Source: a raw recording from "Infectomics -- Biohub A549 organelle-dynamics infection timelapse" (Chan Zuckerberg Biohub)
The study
Live A549 human lung adenocarcinoma cells carrying fluorescent reporters were filmed on Mantis, a combined label-free and light-sheet microscope, in three conditions: uninfected, Dengue virus (MOI 5) and Zika virus (MOI 5), with 81 fields each. The collection follows cell and organelle dynamics during infection.

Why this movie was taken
It is one of 81 fields of the uninfected control, well B2 (no virus or vehicle added), not chosen for any particular event; fields of one well can overlap. Left panel: fluorescence, green = CAAX-mScarlet (plasma membrane), magenta = H2B-IFP (nucleus). Right panel: label-free phase of the same field, one plane. No channel reports infection. There are 11 frames, 120 min apart, from 5 h to 25 h after the other wells were infected (taking the archive's 'hours post perturbation' as the first frame). Scale 0.260 µm per pixel. Fluorescence is a projection that may not span the cells' whole depth, shown with gamma 0.7 and fixed contrast; the brightest parts can saturate. Bleaching, drift and focus are not corrected. Events shorter than 2 h can be missed.

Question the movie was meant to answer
How do the shape, position, number, membranes and nuclei of uninfected cells behave over these 20 h, as a baseline for the infected wells?

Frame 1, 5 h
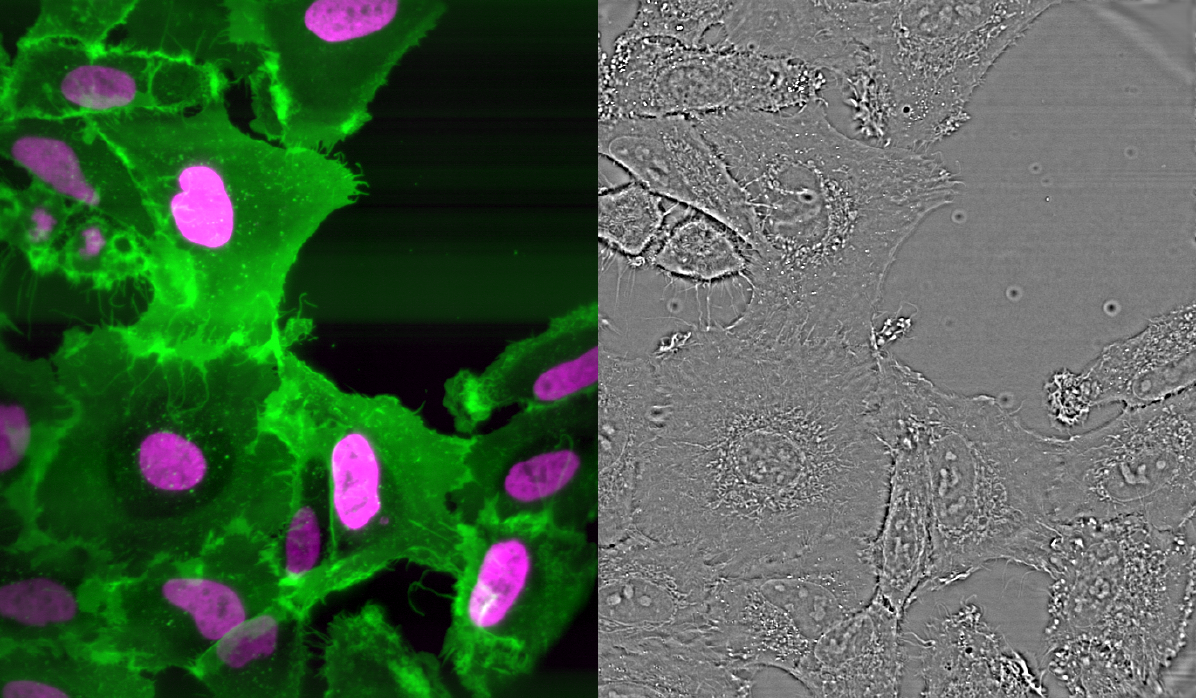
These A549 cells, a lung adenocarcinoma line of alveolar epithelial origin, form a loose, subconfluent sheet bordering bare substrate. CAAX-mScarlet is held in the plasma membrane by its lipid-modified tail, so it outlines edges, protrusions and membrane overlaps; H2B-IFP marks chromatin, and phase adds nucleoli and cytoplasmic granules. A549 cells normally crawl by actin-driven protrusion, attach loosely to neighbours and divide about once a day, so 20 h should capture some divisions and rearrangement. With no virus here, such changes define the baseline for the infected wells.

At 5 h the cells are well spread and mostly in interphase, with smooth oval nuclei and visible nucleoli. The large cell facing the gap has a notched nucleus and a smooth concave free edge, probably under contractile tension between adhesions, while a corner bearing short, finger-like projections reaches into the space. Where it meets the cell below, bright CAAX and long filaments suggest overlapping membranes with filopodia or retraction fibres. CAAX puncta in the cytoplasm are probably endosomal or Golgi-derived vesicles. Beside it, two small, thick cells with small, compact nuclei and radiating fibres are probably daughters of a recent division, still respreading, though the division itself was not filmed. H2B brightness varies between cells, probably mainly through reporter expression.

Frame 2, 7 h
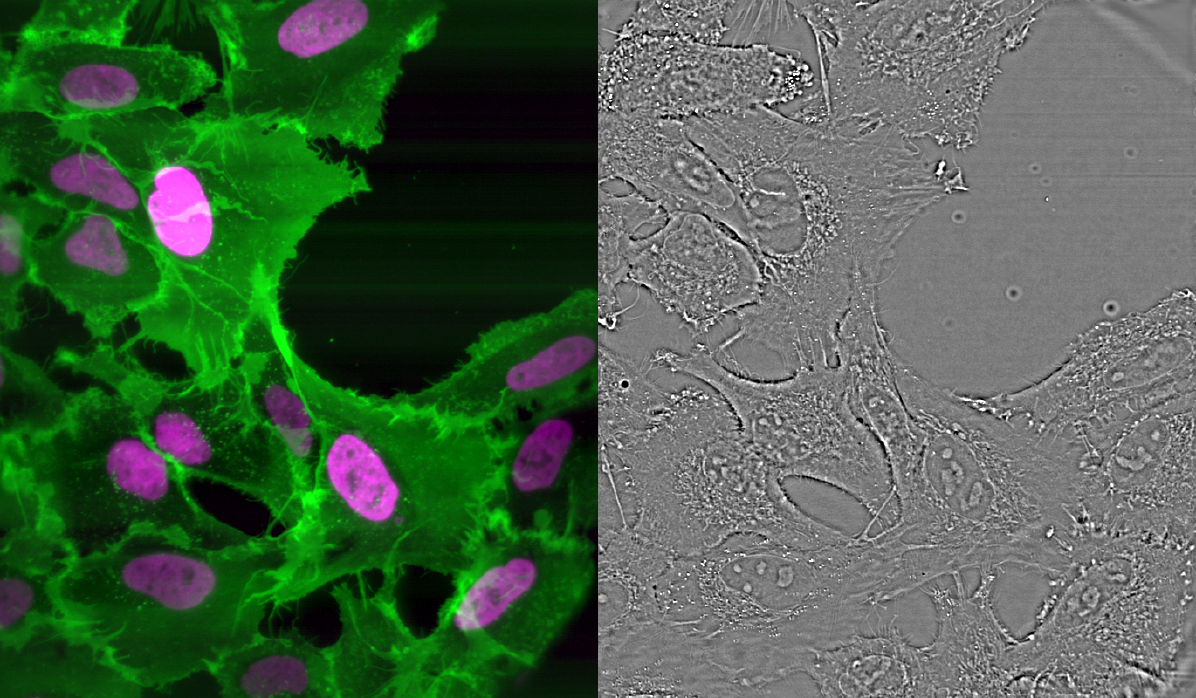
One cell has probably divided and already respread within these two hours. The broad, flat cell with a single oval nucleus is replaced by two smaller, similar nuclei side by side, with a CAAX-marked boundary between them. Mitosis itself fell between frames, but A549 cells usually complete it in about an hour, and their rounding pulls edges inward. That could explain the new openings beside the pair, where daughters and neighbours have not yet refilled the substrate.

The two small cells noted earlier have flattened and their nuclei enlarged, which supports the idea that they were recent daughters rebuilding adhesions and re-expanding their chromatin.

Neighbours are also moving. The slender, dim-nucleus cell has slipped up between the daughters and the bright-nucleus cell, and the formerly ruffled cell across the gap has spread to meet that bright cell, making a nearly continuous concave margin. A tiny H2B body stays beside the bright nucleus, probably a micronucleus, so such bodies also occur without infection.

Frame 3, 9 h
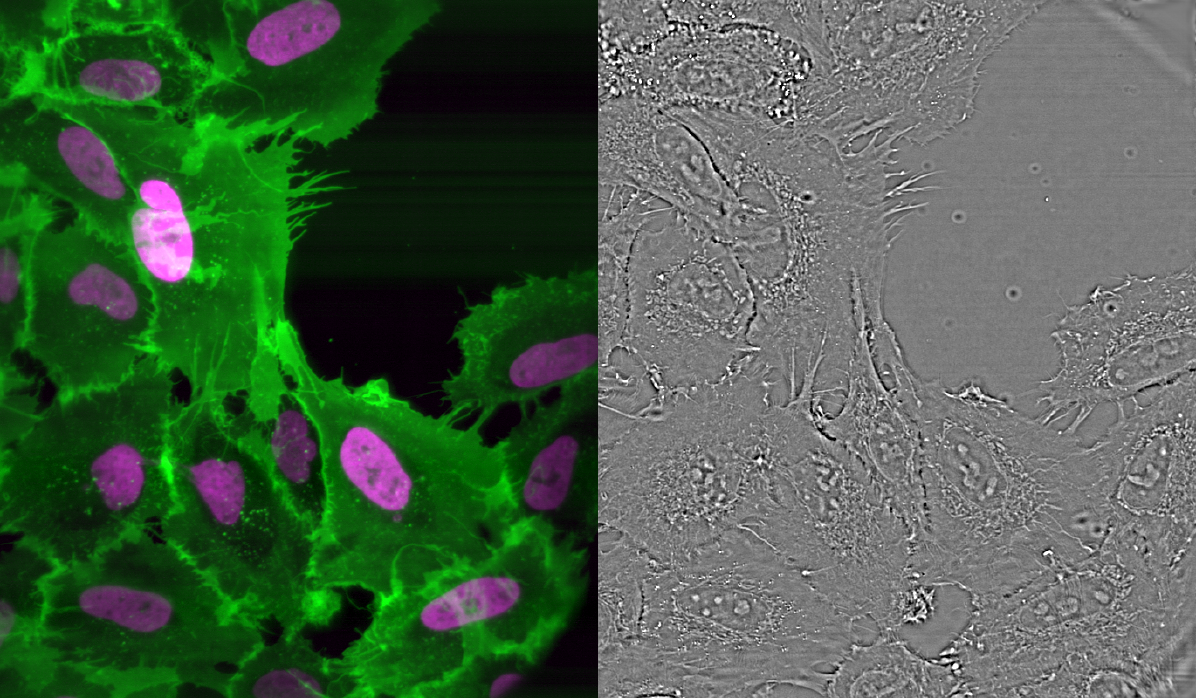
The daughter pair has separated and spread, closing the opening beside it, but the two nuclei remain tied together. Nearly touching at 7 h, they now lie about 26 µm apart, with a spiky CAAX boundary between the cells, and one daughter has spread over the bare patch. Its nucleus tapers toward its sister, and a thin H2B thread runs unbroken between them: a chromatin bridge, which supports the inferred division. In phase a small dense body sits on the thread near the cell boundary, probably the midbody, so abscission may be unfinished. A faint H2B speck beside the other daughter's nucleus may be a micronucleus.

At the free margin, contacts and protrusions are being lost. The notched-nucleus cell has pulled back its pointed corner, leaving straight, thin spikes that are probably retraction fibres still anchored to the substrate. The cell across the gap has withdrawn from the bright-nucleus cell, leaving fibres and an opening, so the continuous margin was temporary. The bright-nucleus cell instead shows a small folded ruffle there, suggesting active actin at its freed edge. Its micronucleus-like body persists.

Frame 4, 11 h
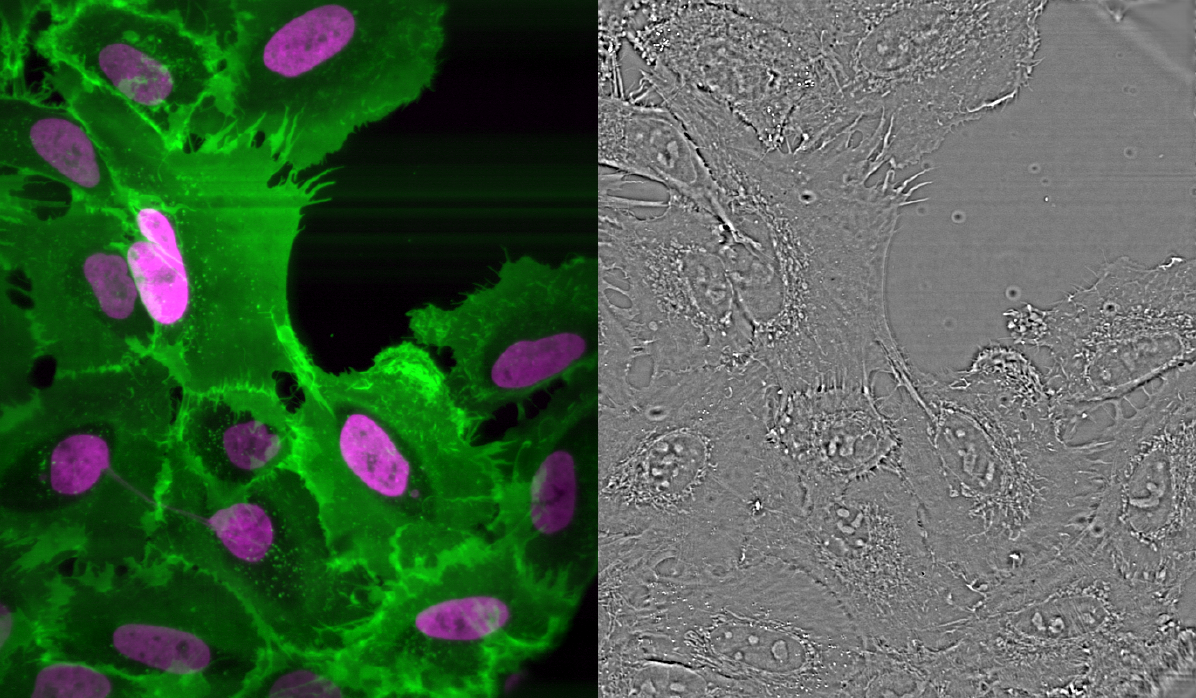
The two daughters are still joined by chromatin as they move apart. The H2B thread between their nuclei, about 14 µm long at 9 h, now spans about 30 µm across the CAAX-marked cell boundary, and both nuclei are drawn to a point where it attaches. The bridge has lasted at least 4 h after the pair appeared, stretching as one daughter moved away from its sister. A compact, phase-dense body again sits on the thread at the cell boundary, as a midbody would, so the cells probably still share a narrow intercellular bridge. The chromatin link probably began with fused or unresolved sister chromosomes; in other cells chromatin caught in the intercellular bridge delays abscission (PMC8699595). Here it arises without virus.

The slender, dim-nucleus cell has moved into the space that daughter vacated and spread into a compact polygon with a rounder nucleus and spiky borders. The opening below the daughters has closed.

At the gap, the bright-nucleus cell's small fold has grown into a broad ruffle, consistent with active actin-driven protrusion. It and the cell across the gap are extending toward each other again.

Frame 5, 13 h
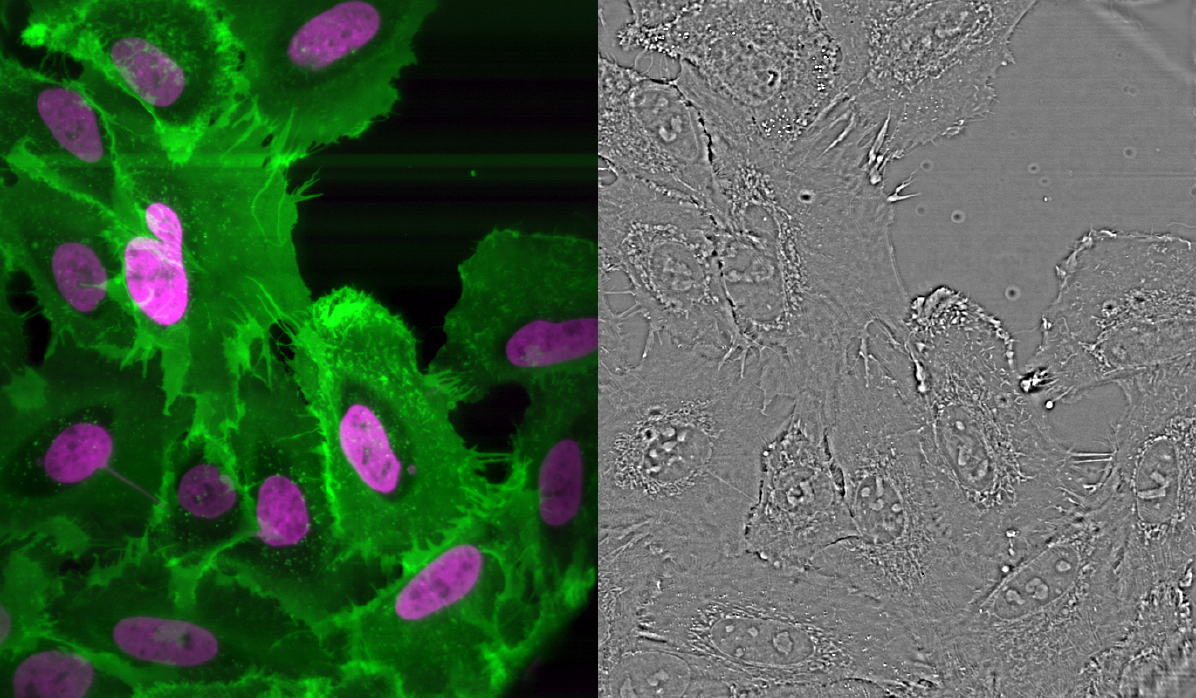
The slender, dim-nucleus cell has wedged between the two bridged daughters, moving across the path of their chromatin bridge. The H2B thread still leaves one daughter's nucleus but can be followed only to the border of the intruding cell. The sister nucleus keeps a small tapered corner facing it, while the rest has become a smoother oval. The bridge may pass over or beneath the intruder, or it may have snapped; this projection cannot decide.

The far daughter has meanwhile shifted toward the bright-nucleus cell and spread upward into the space the dim cell left. The notched-nucleus cell has also extended ragged tongues toward this region, so neighbours are trading territory without leaving a lasting gap.

The bright-nucleus cell has become elongated and polarised: its ruffle now caps a broad protrusion into the bare substrate, probably driven by branched actin, while its opposite flank has narrowed. Its micronucleus-like body persists. The cell across the gap has replaced its spiky corner with a smooth, broad lamella and now meets the bright cell through a small fringe of protrusions.

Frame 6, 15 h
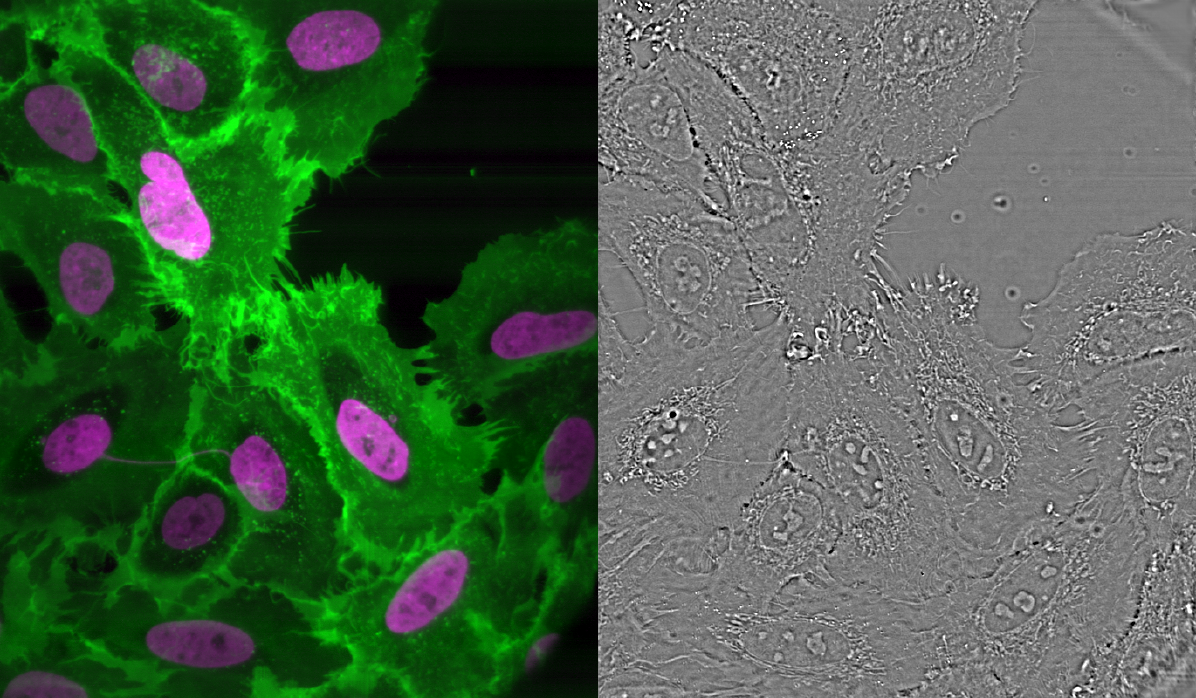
The chromatin bridge did not snap. A continuous H2B thread again joins the two daughter nuclei, at least 8 h after the pair appeared, so the 13 h break was the dim-nucleus cell obscuring it or the bridge lying out of view. That cell has backed out and contracted into a compact, bright-edged shape below the thread. The daughters' nuclei are slightly closer and the bridge now curves, which suggests slack and fits their smoother outlines: tension, rather than the bridge alone, probably drew them to points.

The notched-nucleus cell has withdrawn its ragged tongues and its nucleus has shifted away from the daughters. Dense CAAX folds and fibres now crowd its border with the far daughter and the bright-nucleus cell, probably retracting membrane mixed with ruffles and overlaps. The bright cell's ruffle has become a flatter, spiky front, and its opposite flank has spread to the cell across the gap, leaving only small holes. Its micronucleus-like body persists but sits farther up the nucleus.

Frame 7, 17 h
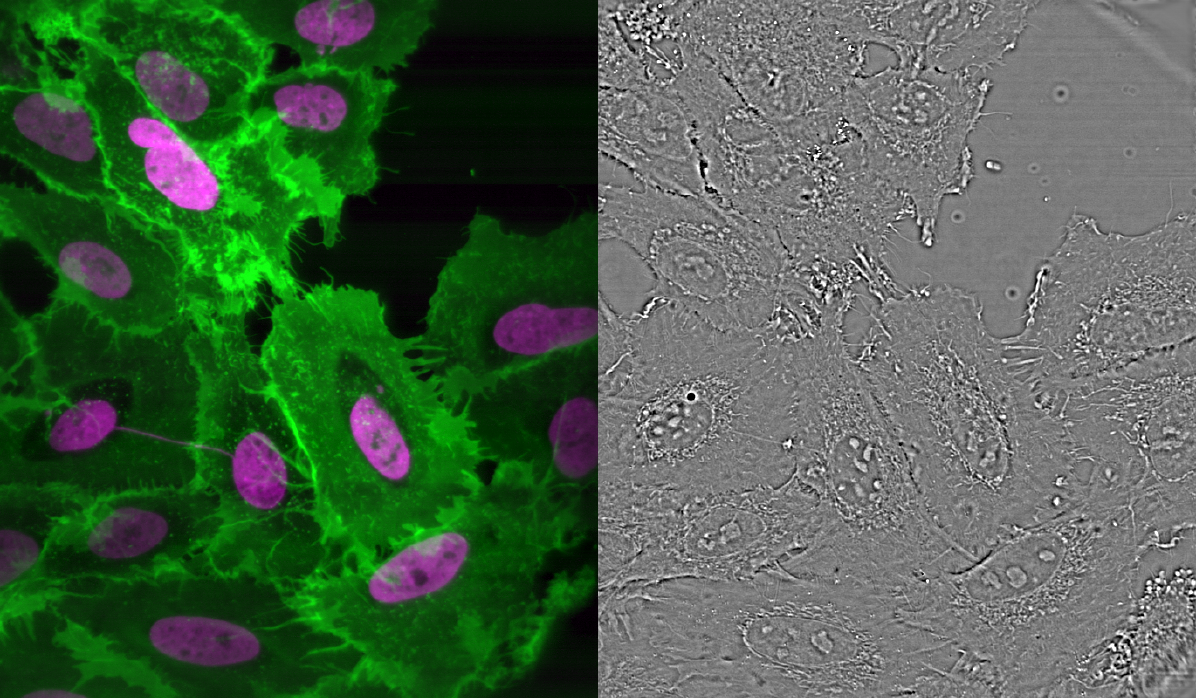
The upper cell beside the gap has probably divided. Its single large nucleus is replaced by two smaller, similarly bright ones, each with a little over half its H2B signal, with a small opening and a CAAX-marked border between their cells. Its broad free edge has drawn back to a narrower, spiky margin with trailing projections, which fits mitotic rounding followed by respreading. Mitosis fell between frames, but the shared-out H2B makes a newly arrived cell less likely. Small chromatin tags protrude from the upper nucleus toward its sister, perhaps lagging chromosome fragments, though no thread joins the pair.

The older chromatin bridge persists at least 10 h after that pair appeared. It is now nearly straight although its nuclei are about as far apart, so it has lost its slack. The dim-nucleus cell has moved away beneath one daughter and flattened, so its crowding may have helped bend the thread.

The notched-nucleus cell keeps withdrawing upward, leaving dense CAAX folds and fibres and a new hole beside the bright-nucleus cell. That cell's ragged front has become a smoother lamella, and its micronucleus-like body persists near the upper end of the nucleus.

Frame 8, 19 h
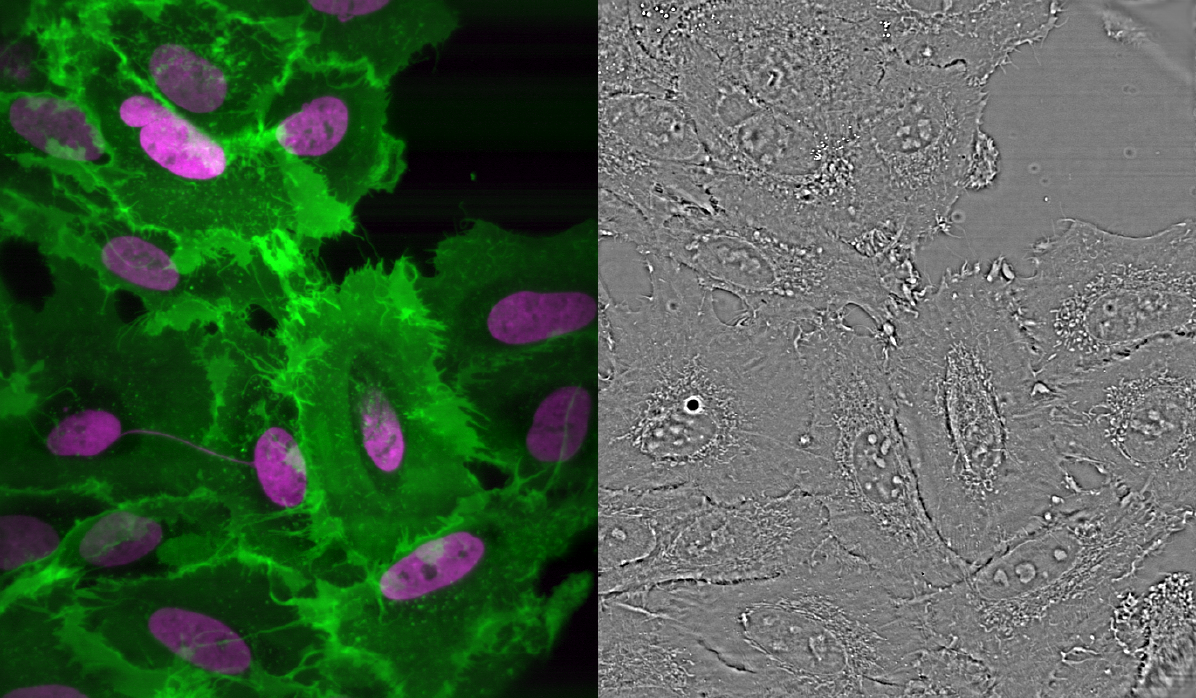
Neighbours are refilling the territory that the notched-nucleus cell gave up. The cell to its lower left, previously broad, has elongated and moved toward the gap, sending a tongue beneath the notched cell's new border. The notched cell's nucleus has shifted farther up, and the folded membrane between it and the gap has smoothed into a thin sheet, so its retreat seems to have turned into respreading. Small openings along the moving cell's lower flank suggest it is pulling free faster than the daughters can fill in.

The older chromatin bridge survives, now at least 12 h after the pair appeared. It spans a slightly wider separation yet curves again, so it has probably lengthened, to nearly 40 µm, perhaps by stretching or drawing chromatin from the nuclei. The midbody-like body still lies on or close to it at the cell boundary, so abscission may still be pending.

The two upper nuclei have moved apart, their opening has closed, and the lower cell has spread with a ruffle at the gap, supporting the inferred division. A chromatin tag still projects from the upper nucleus.

The bright nucleus's upper end has faded, while granular cytoplasm covers that end in phase. The nucleus has probably tilted or been covered, partly leaving the projected depth, so its apparent narrowing need not be real. Its micronucleus-like body is no longer distinguishable, but may be hidden there.

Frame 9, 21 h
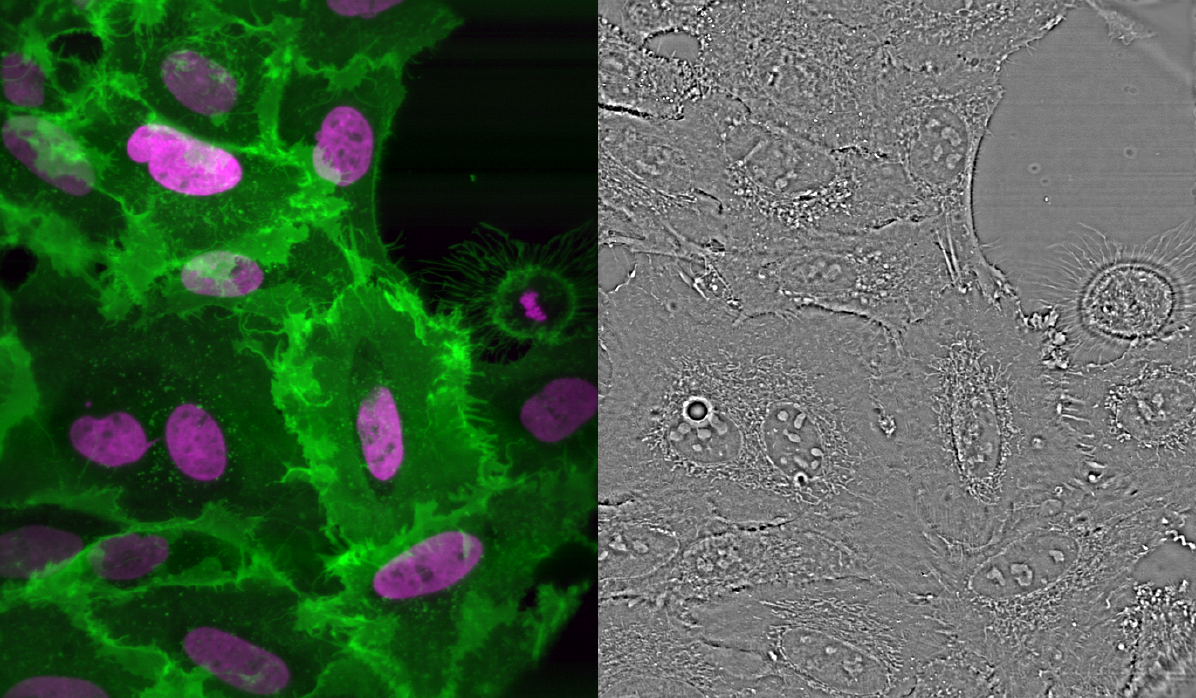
The two bridged daughters have probably merged into one binucleate cell. The CAAX border between them has gone, their nuclei have come to less than half their former separation (about 52 to 23 µm), and one continuous zone of granular cytoplasm with CAAX puncta now surrounds both. In other cells, unresolved chromatin bridges can end in regression of the cleavage furrow, leaving one tetraploid cell (PMC8699595); the midbody-like body seen on the thread suggests these daughters had never fully separated. Once the cytoplasm is shared, microtubule forces could draw the nuclei together. Only a short H2B thread remains between them, so the bridge has collapsed or broken. A thin overlapping boundary could still be hidden.

A round, refractile body that has been swelling beside one of these nuclei since about 13–15 h is now about 4 µm across and dents that nucleus. It is probably a fluid-filled vacuole.

The cell across the gap is in mitosis, the first caught directly here. It has rounded up, its H2B is condensed into a compact, irregular mass (prometaphase or metaphase), and its withdrawn lamella leaves retraction fibres all around.

The migrating elongated cell has advanced toward the gap, closing the openings behind it. The lower upper-pair cell has traded its ruffle for a smooth, concave edge reaching the bright-nucleus cell.

